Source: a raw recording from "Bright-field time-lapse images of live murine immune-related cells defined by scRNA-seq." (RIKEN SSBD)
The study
Single live mouse cells were filmed without labels, then isolated by an automated cell picker and profiled by single-cell RNA sequencing, which gave each cell its type. One set covers three cell lines (T cell, leukemia, hematopoietic progenitor); the other covers primary CD4+ T, CD8+ T and B cells from blood.

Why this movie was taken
It is one of many recordings, collected to pair the appearance of live cells with a sequencing-based identity; it was not chosen for any event. It shows one cell assigned to the T cell line, apparently imaged in a mixture of the three lines (inferred from the file name). Greyscale bright field, Nikon Ti2-E, 20x objective, one focal plane; brightness is optical contrast and depends on focus, not a reporter. 30 frames, 1 min apart, 0 to 29 min. The field is a 32 x 32 µm crop, enlarged 4x to 0.08 µm per pixel, so fine detail is interpolated. The crop appears re-centred on the cell in each frame, so travel cannot be read. No treatment or stimulus is recorded; medium, temperature and substrate are unknown.

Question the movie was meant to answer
What do the outline, surface and interior of this cell look like in bright field, and do they change over 29 min?

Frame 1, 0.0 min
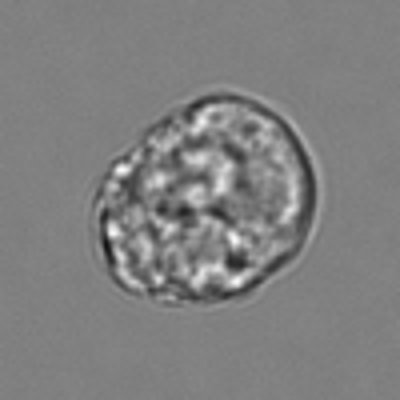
The subject is a single cell from a cultured mouse T cell line, identified afterwards by its transcriptome. In such cells a large nucleus typically takes up much of the volume, and mitochondria, vesicles and lipid droplets crowd the remaining cytoplasm. Beneath the plasma membrane, an actomyosin cortex sets the shape: even tension keeps a cell round, while local weakening lets pressure push out blebs, and local actin assembly drives protrusions. With no stimulus recorded, the movie probes how much an undisturbed cell remodels its surface and interior over half an hour.

At the start the cell appears intact, with a continuous, refractile boundary. It is about 17 µm across, much larger than a resting primary lymphocyte (roughly 6–8 µm in other work), as expected of a growing line. It is also asymmetric: one side bulges as a broad, smooth lobe with relatively even contents, bounded by shallow indentations, whereas the opposite side has a bumpier margin and coarsely granular cytoplasm, probably packed with organelles. The lobe could be a wide bleb or the front of a polarised cell; one frame cannot separate these. Curved dark boundaries in the middle may be nuclear edges or folds, but without a label and in one focal plane the nucleus cannot be outlined securely.

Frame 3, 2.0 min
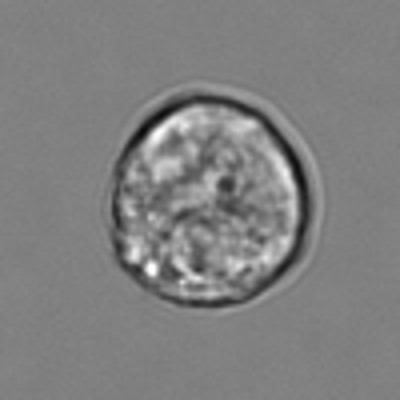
The cell rounds up within two minutes, probably because its actomyosin cortex evens out tension and draws the lobe back into the main body. At 1 min the broad lobe and a bumpy shoulder on the granular side are still present. By 2 min the indentations have smoothed out and the outline is nearly circular, about 16 to 17 µm across. The long axis has shortened while the short axis has widened, so contents were more likely redistributed than lost. The cell could also have rolled to present a rounder profile, and the darker, thicker rim may partly reflect a focus shift.

This quick loss of asymmetry argues against a stably polarised front, but does not prove a bleb. Bright granules remain at one edge, where organelles probably cluster. A curved boundary around a rounded compartment about 6 µm wide recurs in all three frames, so it is probably a real structure, perhaps a nuclear lobe or large vacuole. Individual granules cannot be followed at this interval.

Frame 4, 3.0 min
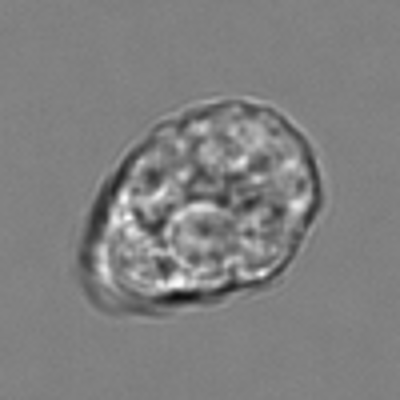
The cell loses its round shape within a minute, so the rounding was a passing state rather than a settled, even cortex. It is now an elongated ovoid, about 21 µm by 15 µm, drawn out toward the side where bright granules clustered at 2 min. At that end, a thin, pale rim extends beyond the granular cytoplasm. This is probably a bleb or flat protrusion that organelles have not yet entered, driven either by pressure through a weakened cortex or by local actin assembly. Small bumps and indentations elsewhere on the margin also suggest uneven cortical tension, although tilting or rolling of an already asymmetric cell could contribute.

The rounded compartment now shows a thin, sharp edge on the side facing the cell centre, partly because of focus, and its opposite side is poorly closed. Its mottled interior and darker central spot would fit a nuclear lobe with a nucleolus, but cytoplasm above or below a fluid vacuole would look mottled too. The surrounding granules have changed pattern too much to trace.

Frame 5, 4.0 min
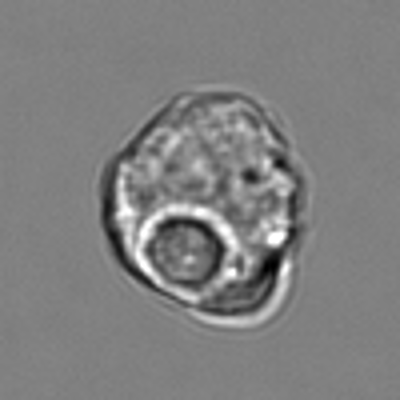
The cell has changed its protrusion again: the thin rim at the drawn-out end is gone, and a smooth, organelle-poor lobe about 7 µm wide now bulges from a neighbouring part of the margin. Its rounded outline and notched base, with a bright granule beside the notch, favour a pressure-driven bleb where the cortex has weakened or detached. In other cells a bleb expands for about 10 to 30 s and retracts over 1 to 2 min [PMC4632591], so one can appear fully grown between two frames here. Whether the old protrusion retracted, shifted along the margin or was carried round by cell rotation cannot be told at one-minute spacing. The body has shortened to about 19 by 16 µm.

The 6 µm compartment is now a closed ring with a dark edge and broad bright halo, and lies only about 1 µm from the margin. The ring shows a discrete rounded body, but the strength of its border depends on its height relative to focus and does not identify it: a vacuole with contents, an engulfed body, a nuclear lobe or a bleb viewed end-on all remain possible.

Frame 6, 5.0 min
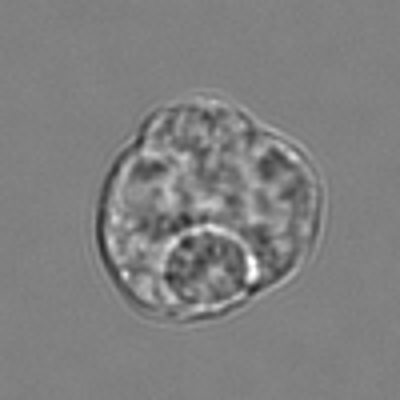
The cell has lost the organelle-poor bleb within a minute, and a broad, shallow lobe about 9 µm wide now bulges from the opposite side of the body, with a notch at each edge. Granular material fills this lobe, so cytoplasm and organelles already occupy it. The notches probably mark local cortical contraction, with contents pushed between them, although rolling could have brought an existing bulge into profile. The body is now about 18 by 17 µm, again without a lasting long axis, so the cell keeps reshaping without settling on one front.

The rounded compartment persists near the margin at about 6 µm across inside its border, but its broad halo has shrunk to a thin bright rim and its interior is coarsely mottled, much like the surrounding cytoplasm. The cell's own edge has also lost contrast, so the halo was probably largely a focus effect. A cytoplasm-filled bleb seen end-on, an engulfed body and a nuclear lobe all fit; a vacuole also fits, because cytoplasm above or below it could supply the mottling.

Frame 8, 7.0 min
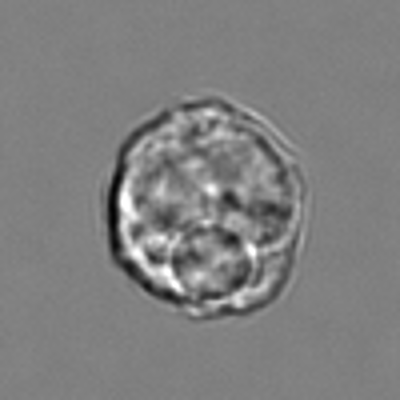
The cell pulls the organelle-filled lobe back into its body while a smaller bulge forms on the side near the rounded compartment. By 6 min the lobe's notches have opened into a tapered end, which is blunter at 7 min, as expected if cortical tension is evening out there. Beside the compartment, a pale pocket a few micrometres wide appears at 6 min and remains at 7 min, separated from the granular cytoplasm by a curved inner boundary. It is probably a bleb lifted off the old cortex; an overlapping fold, or cytoplasm beside a nuclear edge, would look similar. The outline narrows to about 16 by 18 µm, but tilt prevents reading this as volume loss.

The rounded compartment stays close to 6 µm across inside its border, on the same side of the cell and about 1 µm from the margin, while lobes come and go within a minute or two. That persistence favours a durable internal body, such as a vacuole, an engulfed body or a nuclear lobe, over a bleb seen end-on, although its closeness to the margin keeps the bleb possible.

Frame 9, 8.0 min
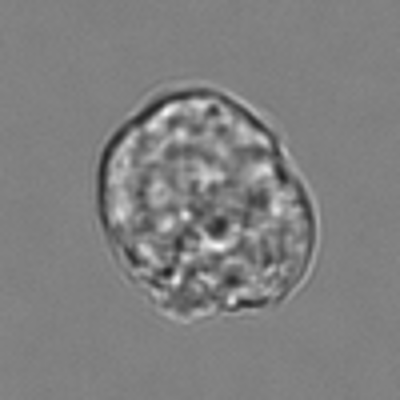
The cell bulges again within a minute, now as a broad lobe about 10 µm wide on the side that held the pale pocket. A sharp notch marks one edge of the lobe, and granular material fills it with no inner boundary left. If the pocket was a bleb, cytoplasm has probably entered as the old cortex beneath it broke down; rolling of the cell could also bring a filled bulge into profile. The opposite flank stays smooth, while the margin near the compartment's former position is crumpled into small bumps, perhaps membrane folding over a contracting cortex.

The rounded compartment can no longer be recognised. It may have changed height as the cell reshaped or turned: in bright field a transparent body almost vanishes at exact focus [PMC3928359]. An end-on bleb that retracted would also vanish, so one missing frame does not decide its identity. A dark spot about 2 µm wide with a bright crescent, possibly a vesicle or lipid droplet, now stands out in the interior; it cannot be matched securely to earlier granules.

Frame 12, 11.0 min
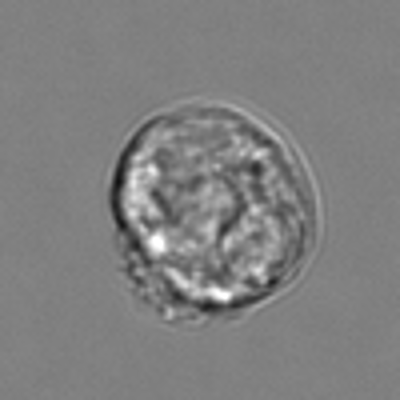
The cell absorbs the broad lobe and confines its remaining roughness to one flank. The lobe's notch is gone by 9 min, while a granule-filled knob about 9 µm wide pushes out where the margin was crumpled at 8 min. The knob flattens at 10 min, and by 11 min a smooth, nearly circular body about 17 µm across carries only a ragged fringe there, some 2 to 3 µm deep. Cortical contraction probably drew the knob's contents inward, leaving folded surface membrane; a thin protrusion at another focal depth would look similar. This flank has been rough in every frame since 8 min, so cortical unevenness can outlast single lobes.

A rounded, mottled compartment about 6 µm wide stands out at 9 min, some 4 µm along the periphery from its place at 7 min. Its border is now bright inside and dark outside, the reverse of 7 min, while the cell's own edge keeps its order. This suggests that the compartment moved through focus, which would explain its absence at 8 min. In another cell of this line two such bodies lie side by side with opposite border contrast, so the order marks height rather than kind. A lobe folded over the body remains possible. By 10 and 11 min, curved boundaries separate the compartment from a finer-textured centre, perhaps an indented nucleus.

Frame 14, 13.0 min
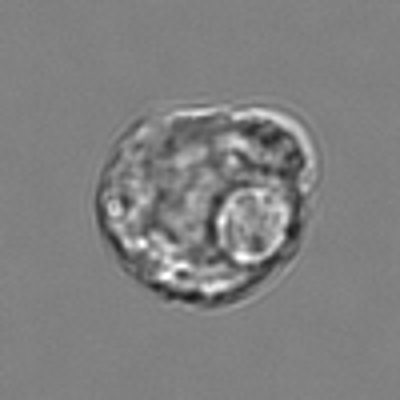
The cell stretches and recoils within two minutes, probably as cortical tension squeezes its middle and then relaxes. At 12 min it is about 21 by 15 µm, with a shallow indentation on each flank and contents filling both ends. By 13 min the main body is compact again, so this was a passing deformation rather than lasting polarity or a division furrow. A new lobe about 8 to 9 µm wide, notched at both edges and containing granules, now bulges near the rounded compartment. The ragged flank, still uneven at 12 min, has mostly smoothed, perhaps because the bulging body took up its folded membrane; rolling or focus could also hide the folds.

The rounded compartment stays in the same region and is about 6 µm wide at 13 min, with a sharper edge partly from focus. Its persistence through this reshaping weakens the folded-lobe idea and again favours an internal body. The finer-textured centre still lies beside it, consistent with an engulfed body or content-filled vacuole indenting the nucleus, though a nuclear lobe remains possible.

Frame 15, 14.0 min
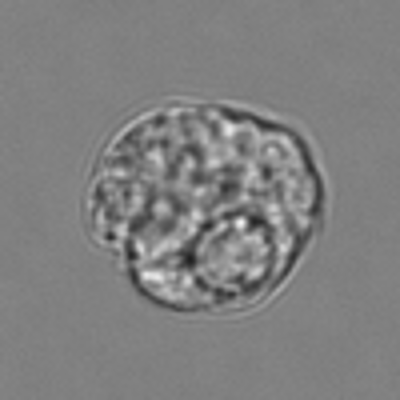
The cell shifts its bulging to the opposite side within a minute, so cortical weakness is still local and short-lived. The notched lobe of 13 min has spread into a broad shoulder with only a shallow dent left, as if its contents have rejoined the body. Across the cell, a granule-filled lobe now overhangs one deep notch, probably where the cortex contracts beside a weaker stretch, though rolling could bring a fold into profile. The body measures about 19 by 17 µm.

The rounded compartment stays 6 to 7 µm wide but lies about 3 µm from its former place relative to the cell outline, with a strip of cytoplasm still separating it from the margin. Keeping its shape while shifting favours a cohesive internal body, carried by flow or rotation. Its rim has turned from bright to dark, probably through focus. Coarse granules now cover the finer-textured centre, so my inference of an indented nucleus there is less secure: they may overlie it at this focus, or that texture may never have been nuclear.

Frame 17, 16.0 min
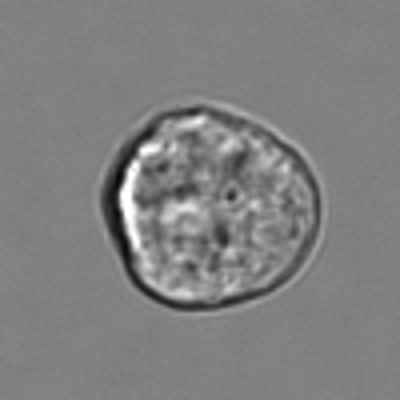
The cell takes the overhanging lobe back into its body within a minute, probably as cortical tension evens out and closes the deep notch. By 15 min it is smooth and nearly round, about 17 µm across, and at 16 min it remains compact, about 17.5 by 16.5 µm, with one end slightly tapered. Along about 10 µm of the flank that carried the lobe, the edge becomes a thick dark-and-bright band. A focus shift alone should alter the rim more evenly, so that side has probably become steeper through tilting or local contraction; a fold pressed against the body would look similar.

The rounded compartment, about 7 µm wide and sharply bounded at 15 min, cannot be recognised at 16 min. It was similarly lost at 8 min before a matching body reappeared, so rotation or defocus is likelier than its breakdown. A dark granule beside its rim at 15 min may be a vesicle or droplet, but cannot be matched to the ringed dark spot near the cell centre at 16 min.

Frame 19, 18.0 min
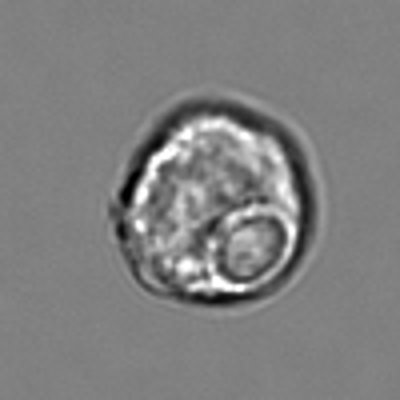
The cell ruffles one flank and then smooths most of it within two minutes, probably through brief actin assembly or cortical contraction that throws surplus membrane into folds. At 17 min a ragged fringe 2 to 3 µm deep rises on the flank that showed the thick band at 16 min, which strengthens the fold explanation for that band. By 18 min only a small nub remains there, and a smooth, thin-edged bulge about 5 µm wide lies next to it, perhaps a new bleb. The thick edge now surrounds most of the body, so the cell may have become taller, or focus may have shifted.

The rounded compartment is back, about 6 µm wide and fully bounded, so its absence at 16 min was not breakdown. It shifts about 2 µm along the periphery by 18 min, carried by flow or rotation, and gains a dark inner edge and a broad bright outer border as the cell's own rim thickens. That change in contrast again points to a different height or focus. Its closed outline would fit an engulfed body, a vacuole or a nuclear lobe, and a body lying above or below the cell is not excluded.

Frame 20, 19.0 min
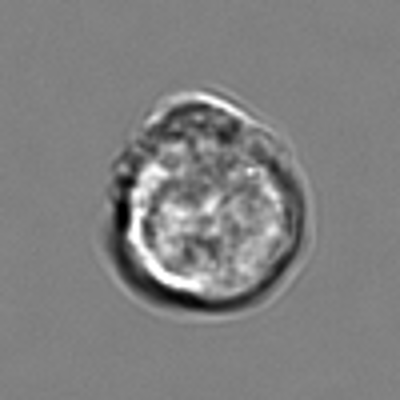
The cell pushes out a cap where its margin was smooth a minute ago, so the thick, even edge at 18 min was not a settled state. The cap is about 9 µm wide and 3 µm high, and granules already fill it, probably because cortical tension drives cytoplasm into a locally weaker stretch. Small bumps flank it on one side and a pale, nearly granule-free pocket 2 to 3 µm wide on the other, perhaps folds and a fresh bleb. The cap's edge is bright while most of the remaining rim stays dark, so the cap probably lies at a different height or is thinner; rolling could also have exposed it. The small bulge of 18 min has merged into a smooth flank.

The rounded compartment is unrecognisable for the third time, replaced by coarse texture. The nearby rim is still thick and dark, so focus has probably not shifted for the cell as a whole, but the compartment could have changed height inside it. Its border was already changing contrast between 17 and 18 min, as expected of a body moving relative to the focal plane. Rotation, or a body lying above or below the cell, also remains possible.

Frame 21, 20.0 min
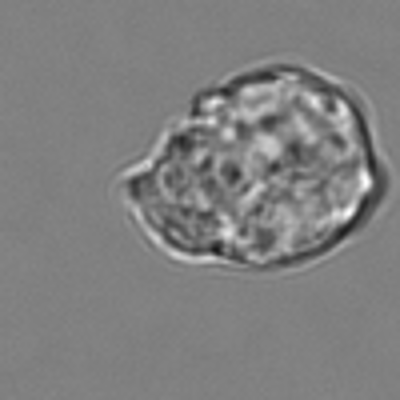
The cell elongates again within a minute, from a compact body to about 21 by 16 µm, by extending a broad lobe from the flank that had a thick, steep edge at 19 min. Granules fill the lobe, so cytoplasm has probably flowed into it through a waist marked by a step on one flank and a shallow notch on the other. Cortical contraction there could drive the flow, but the lobe's pointed tip is less typical of a pressure-inflated bleb and suggests local actin assembly or a membrane attachment under tension. The lobe has a thin, bright edge like the earlier cap, while the main body's rim stays dark, so it probably lies at another height or is thinner. The cap may have enlarged and rotated into this position.

A ringed dark spot about 2 µm wide near the lobe's base could be a vesicle or droplet. The 6 to 7 µm compartment remains unrecognisable. The cell now sits off-centre in the crop, but this cannot be read as migration.

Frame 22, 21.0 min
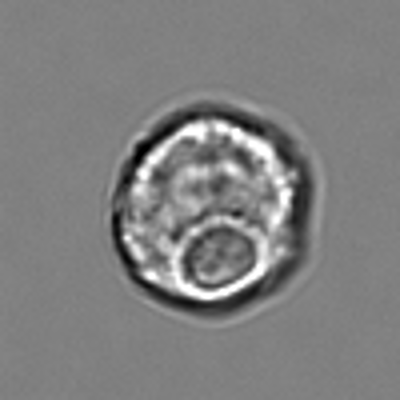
The cell takes back its pointed lobe within a minute and rounds to about 16 by 17 µm, probably because cortical tension evens out and returns the lobe's contents to the body. Its projected area has shrunk by about a tenth, so it has probably become taller or tipped its long axis toward the viewer; volume loss need not be involved. The broad dark-and-bright rim fits a steeper edge, although a focus shift contributes. A tip firmly attached to the substrate now seems less likely.

The rounded compartment is back near the margin, about 7 µm across including its bright border, so its third disappearance was not breakdown either. It lies on the same side of the cell as at 18 min, which argues against a large roll in between; a change of height that took it through focus would explain the gap more simply. Its border is bright outside and dark inside, as at 4 to 7 min, but it was bright inside and dark outside at 9 to 14 min although the cell's own rim kept its order. The contrast therefore tracks height or focus and gives no reading of refractive index. That clue would not separate a vacuole from a nucleus anyway, because nucleoplasm can also have a lower index than cytoplasm, as measured in HeLa cells [PMC8816383].

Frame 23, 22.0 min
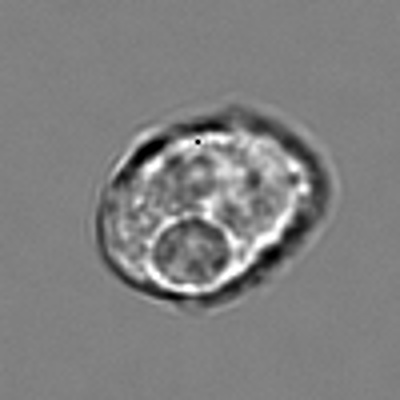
The cell elongates again within a minute, to about 19 by 15 µm, so the compact state at 21 min was as brief as earlier roundings. Uneven cortical contraction probably squeezes the flanks and pushes cytoplasm toward the ends. The flank beside the rounded compartment has straightened and keeps a broad, slightly bumpy dark edge. At the nearby end, granules reach almost to a thin rim, suggesting a lower, filled bulge. A tipped long axis swinging back into view would look similar.

The compartment stays near the margin, about 2 µm from its place at 21 min, with the same bright-outside, dark-inside border, so its height relative to focus has probably changed little. Its profile changes from oval toward round, about 5.5 to 6 µm across inside the border, perhaps through a small turn or eased compression. The changing mottling inside it could belong to moving contents or to cytoplasm above or below, so a vacuole, an engulfed body and a nuclear lobe remain unresolved. Two diffuse dark spots about 1 µm wide near the opposite end may be vesicles or droplets.

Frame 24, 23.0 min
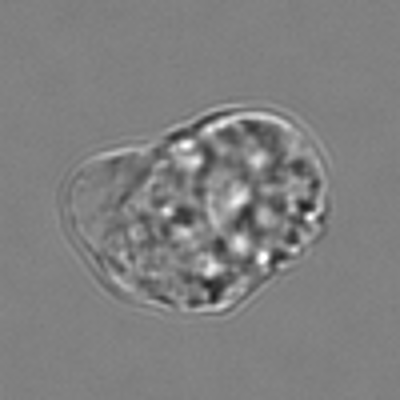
The cell inflates a broad, organelle-poor lobe at one end within a minute, most likely a bleb in which pressure drives fluid cytoplasm through a weakened cortex before organelles follow. The lobe is about 9 to 10 µm wide, with a smooth, rounded margin and a notch on one flank. An oblique line partly separates its nearly clear contents from the granular body, perhaps the old cortex or a fold; an actin-rich sheet, or a smooth nuclear lobe pushed to that end, could look similar. Granules crowd the opposite end, where small bumps suggest a more contracted cortex. The whole cell now spans about 21 by 16 µm.

The rounded compartment is unrecognisable for the fourth time. The thick dark rim has thinned around almost the whole cell at the same moment, falling to about half its contrast, so focus or cell height has probably changed enough to hide the compartment; rotation could add to it. A short curved line near the centre may be a nuclear edge, but cannot be matched to the compartment.

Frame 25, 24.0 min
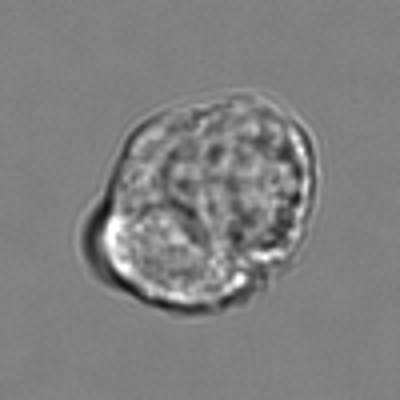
The cell loses its clear lobe within a minute and gains a broad, granule-filled one on an adjoining side, probably because cortical tension returns the clear lobe's contents to the body while another region bulges. A sharp notch on one flank and a shallower dent on the other set off the new lobe, about 13 µm across at its base, as if the cortex contracts between them. Fine granules fill it, so the clear lobe could instead have been invaded by cytoplasm and rolled into this position. The thick dark-and-bright edge is confined to the lobe, suggesting it is steeper or taller than the rest; focus alone should not affect one side so strongly.

A rounded, fine-textured compartment about 7 µm wide lies within the lobe, bounded by a dark arc toward the body but poorly closed outward. If it is the earlier one, its fourth disappearance was not breakdown either, and it may help distend the lobe. A nuclear lobe, an engulfed body or a vacuole still fits.

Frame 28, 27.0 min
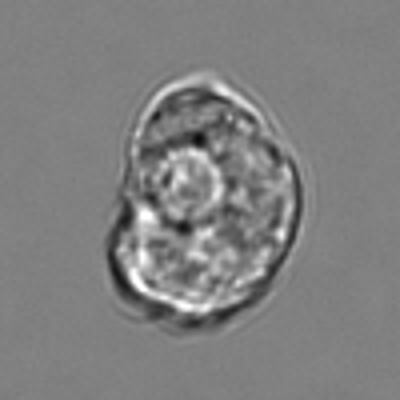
The cell rounds up and then throws out a cap, repeating its cycle of cortical evening and local yielding. By 25 min the notched lobe is absorbed into a nearly circular body about 17 µm across. At 26 min a small granule-filled bulge swells beside a notch, and by 27 min the cell spans about 20.5 by 15.5 µm. The cap at one end is 10 to 11 µm wide, and an oblique dark line separates its fairly even, granule-poor contents from the body. It is probably a bleb that organelles have barely entered, with the line perhaps old cortex; an actin-rich protrusion or a fold remains possible.

The rounded compartment is lost at 25 min but recognisable again at 26, and by 27 min is a closed ring 5 to 6 µm wide. Between 26 and 27 min it shifts more than 4 µm relative to the cell centre, across to the half of the cell that bears the cap and close to the cap's base. Either cytoplasm flowing toward the cap carried it, or the cell rolled. Granular cytoplasm surrounds its outline, favouring an internal body, although one lying above or below is not excluded. Its border is now bright inside and dark outside, the reverse of 21 and 22 min, so its height relative to focus has changed.

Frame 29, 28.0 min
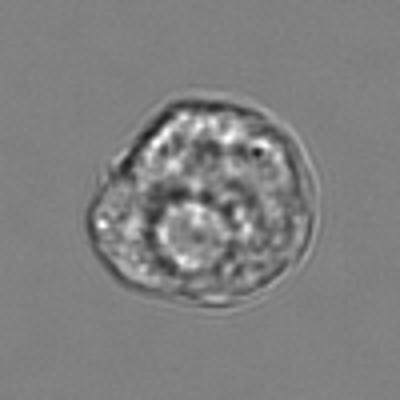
The cell takes back its granule-poor cap within a minute and returns to a compact body of about 18 by 17 µm, probably as cortical tension drives the cap's contents inward. A granule-filled shoulder about 9 µm wide now bulges from an adjoining side, set off by a notch where a straight, dark flank ends. Contents may have flowed there, or the cap may have filled and rolled into this position. A thin pale crescent along the opposite margin could be a shallow bleb, although an optical fringe is possible.

The rounded compartment stays visible as a closed ring 5 to 6 µm wide with the same border contrast. It has moved back by more than 4 µm, away from the end that bore the cap, and again lies 2 to 3 µm from the margin, as close as at 27 min but beside a different flank. Its return as the cap collapses suggests that it is carried with the flowing cytoplasm, though rolling would look similar. Keeping its size while the outline shifts around it again favours a cohesive body. Dark, beaded material surrounds much of it, perhaps organelles clustered at its surface. Its finer interior and small dark central spot keep a nuclear lobe with a nucleolus possible, alongside an engulfed body or content-filled vacuole.

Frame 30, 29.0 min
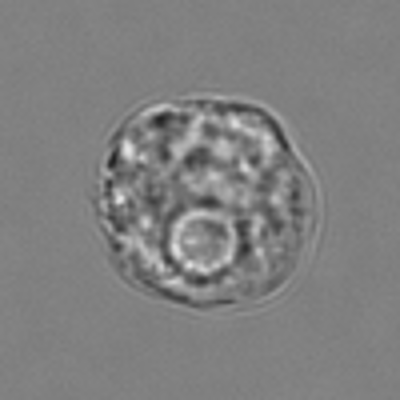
The cell draws its granule-filled shoulder back into the body and rounds to about 18 by 17 µm, probably as cortical tension evens out across the notch and straight flank of 28 min. Fine dark beads line the former shoulder side, perhaps small membrane folds or organelles under the cortex. On the opposite side, the pale crescent has deepened to nearly 2 µm and now ends at a shallow dent, which strengthens the shallow-bleb reading.

The rounded compartment is a sharp, nearly circular ring about 5.5 µm wide, still 2 to 3 µm from the margin. Its roundness while the outline shifts favours a vacuole or engulfed body under its own surface tension. Its dark central spot has given way to a bright off-centre one, so my nucleolus suggestion is weaker, though focus contributes and a nuclear lobe is not excluded.

Across 29 min the cell stayed intact and kept remodelling, without a lasting front or visible division.

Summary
The cell probably keeps its shape through a balance between tension in its actomyosin cortex and internal pressure. Where the cortex weakens, cytoplasm bulges out, and renewed contraction draws it back. Label-free images show only the resulting shapes, so this mechanism is inferred. The broad lobe at 0 min was gone by 2 min, and the cell then alternated between compact forms (about 17 µm at 11, 15, 21 and 25 min) and elongated forms (about 19 to 21 µm long at 3, 12, 20, 22 to 24 and 27 min). Most lobes were gone or changed by the next frame or two and arose on different sides, compatible with blebs in other cells, which expand in 10 to 30 s and retract over 1 to 2 min [PMC4632591]. Some were organelle-poor, probably blebs (4, 23, 27 min), and others were granule-filled (5, 8, 19, 24, 28 min). Surface roughness on one flank lasted longer, from 8 to 12 min. A rounded compartment 5 to 7 µm wide recurred through the movie, lost at 8, 16, 19–20, 23 and 25 min. The cell remained intact, without division or a lasting front.

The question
The movie answers this partly. The outline is clear: it varies from nearly round to ovoid, bears short-lived lobes and notches, and changes visibly in almost every minute (smooth lobe at 0 min, compact at 16, ovoid at 22, rounded with a shallow bulge at 29). It changes more from frame to frame than in three other cells of this line, which stayed rounder. The surface is partly answered: smooth stretches alternate with bumps and ragged fringes (8 to 12, 17 min), but folds, thin protrusions and blebs cannot be told apart securely. The interior is coarsely granular, with a recurrent rounded compartment (clearest at 4, 22 and 29 min). Its identity, the nucleus and individual granules remain unresolved, because rotation, focus and one-minute spacing confound their changes.

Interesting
1. The rounded compartment kept a similar size (about 6 µm inside its border early, 5.5 µm late) and, where visible, stayed in the same half of the cell except at 27 min, so the cell probably did not tumble freely. Its border was bright outside at 4 to 7 and 21 to 22 min but bright inside at 9 to 14, 17 and 26 to 29 min, while the cell's rim kept its order. All its absences except 16 min fall between opposite states, as expected of a transparent body passing through focus, where it nearly vanishes [PMC3928359]. Another cell of this line held two such bodies, which makes a vacuole or engulfed body likelier than a nuclear lobe; T cells can take up fluid by macropinocytosis, and macropinosomes reach 10 µm [PMC9630563]. I am fairly confident that the structure is real, but not of its identity, its confinement to the interior or any shrinkage. Z-stacks with DNA, membrane and lysosomal dyes, plus an extracellular fluid tracer, would test these.

2. Lobes came and went without settling on one side, suggesting local cortical instability rather than stable polarity. I am confident of the shape changes, but only moderately of the bleb reading, since rolling could contribute. Filming LifeAct and a membrane marker in 3D every second or two, with and without blebbistatin, would test it; many cells would show whether this is typical or reflects stress.

3. Ragged flanks followed lobe loss (8 to 11 min, 17 min), perhaps as folded membrane reserves that later bulges use. This is a guess from few events. Fast membrane-labelled volumetric imaging, combined with osmotic swelling, would test whether folds unfold as the surface expands.

